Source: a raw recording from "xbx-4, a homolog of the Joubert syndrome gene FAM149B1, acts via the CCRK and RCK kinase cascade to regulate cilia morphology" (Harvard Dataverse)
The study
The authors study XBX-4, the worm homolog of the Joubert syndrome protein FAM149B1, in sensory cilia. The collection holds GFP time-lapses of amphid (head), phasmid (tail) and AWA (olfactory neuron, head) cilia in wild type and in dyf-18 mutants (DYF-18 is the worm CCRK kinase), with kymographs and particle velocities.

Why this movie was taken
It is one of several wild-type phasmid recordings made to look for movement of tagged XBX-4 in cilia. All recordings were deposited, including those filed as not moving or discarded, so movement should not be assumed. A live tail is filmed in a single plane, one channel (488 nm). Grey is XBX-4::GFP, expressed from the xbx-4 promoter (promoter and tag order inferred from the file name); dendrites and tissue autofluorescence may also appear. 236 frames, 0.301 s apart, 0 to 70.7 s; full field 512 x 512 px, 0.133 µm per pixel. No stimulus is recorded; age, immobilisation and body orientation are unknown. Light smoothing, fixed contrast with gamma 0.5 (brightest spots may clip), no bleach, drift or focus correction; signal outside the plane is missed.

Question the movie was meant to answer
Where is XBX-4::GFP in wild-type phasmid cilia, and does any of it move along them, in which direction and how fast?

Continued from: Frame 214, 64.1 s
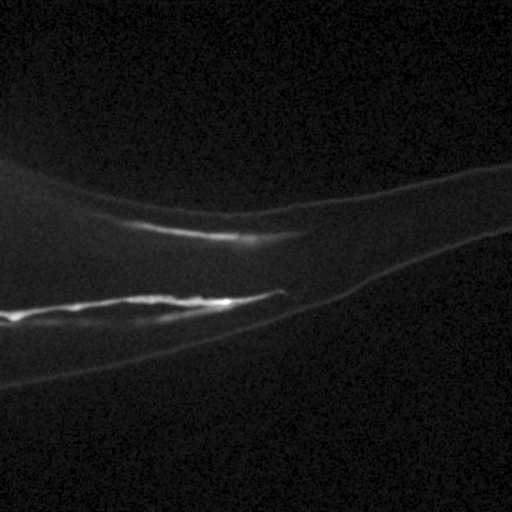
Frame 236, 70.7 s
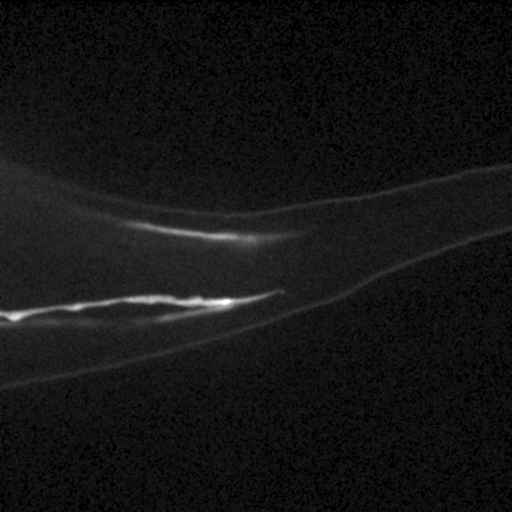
The phasmid neurons end the recording with XBX-4::GFP laid out much as it began: along the dendrites, brightest at the presumed ciliary bases and fading along the cilia. In the better-resolved organ the bent tip, bright at 64.1 s, drops below its average by 65.3 s while a weak pulse seems to move baseward through the distal cilium until about 67.7 s. That order fits XBX-4 leaving the tip, but this track is only slightly stronger than chance and a small focus change occurs at about the same time.

Across 70.7 s, XBX-4 moves in both directions in the cilia: outward at about 0.4 µm/s near the base and 0.6 to 0.75 µm/s farther out, and baseward at about 0.7 to 1.05 µm/s. The pulses are weak, mostly 5 to 15% above the steady signal, so a larger pool that diffuses, is bound or rides unresolved trains must account for the rest. Co-imaging an IFT protein would show whether XBX-4 rides the same trains.

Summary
Phasmid neurons make ciliary proteins in the cell body and send them down the dendrite, past the ciliary base, into cilia lying in a glial channel. In this tail, XBX-4::GFP fills the dendrites, peaks near the presumed ciliary bases and weakens along about 8 µm of presumed cilium. That layout persists from 0.0 to 70.7 s, with dendritic swellings holding their positions. Beneath it, faint pulses of XBX-4 travel along the cilia in both directions, for example outward from 36 to 44.5 s and baseward from 53.6 to 58 s. The better-resolved bent tip brightens and dims over about a second, at times as a baseward pulse leaves it (27.7 and 54.2 s); the other organ's hook varies only as noise. Brief shared steps of all structures by about 0.13 µm (28.3, 46.0 and 51.1 s) are image displacement. The less-resolved organ and the dimmer dendrite lose roughly 30% while the bright dendrite gains about 25%, largely between 28 and 32 s. Opposite changes mean mainly a shift in focus, with at most modest bleaching.

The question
The movie answers this. XBX-4::GFP is in the phasmid dendrites, strongest near the presumed ciliary bases, and in the cilia out to their bent ends. Without a basal body or transition zone marker the exact boundary is inferred, and overlap of two neurons may add to the bright patch. Some XBX-4 moves along the cilia. In the better-resolved organ at least eight outward pulses and six baseward ones rise above chance, outward at 0.35 to 0.4 µm/s near the base and about 0.6 to 0.75 µm/s farther out, and baseward at about 0.7 to 1.05 µm/s. The other organ shows outward pulses at 0.6 to 0.7 µm/s and weaker baseward signal. No such movement appears beside the cilia. Slow departure and later speeding up resemble kinesin-II and OSM-3 transport in phasmid cilia (PMC11043347); baseward runs are slower than the 1.7 µm/s reported for IFT-dynein trains (PMC5331336). Pulses are mostly 5 to 15% above the steady signal, so most XBX-4 is outside resolvable trains, and only an IFT marker imaged alongside could prove that XBX-4 rides them.

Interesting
1. One pulse leaves the base at 36 s at about 0.4 µm/s and reaches 0.75 µm/s after 40 s. I am confident that it speeds up; handover from kinesin-II to OSM-3 is a probable cause. Imaging XBX-4 in kinesin-II or OSM-3 mutants would test it.

2. The dendritic swellings hold XBX-4 in fixed places for 70.7 s, without directed movement through them that I could detect. They could be wider stretches or retained pools; I am confident they persist, not why. A co-expressed cytosolic fluorescent protein would reveal extra volume, and photobleaching one swelling would test exchange.

3. The better-resolved bent tip brightens for a second or two (27.7, 53.6 and 64.1 s) and then dims; in the first two cases a baseward pulse follows. Turnaround of XBX-4 cargo at the tip is a moderately confident reading; focus could contribute, since phasmid tips are commonly bent out of plane (PMC5331336). Fast volumetric imaging with a ciliary membrane marker would check this.

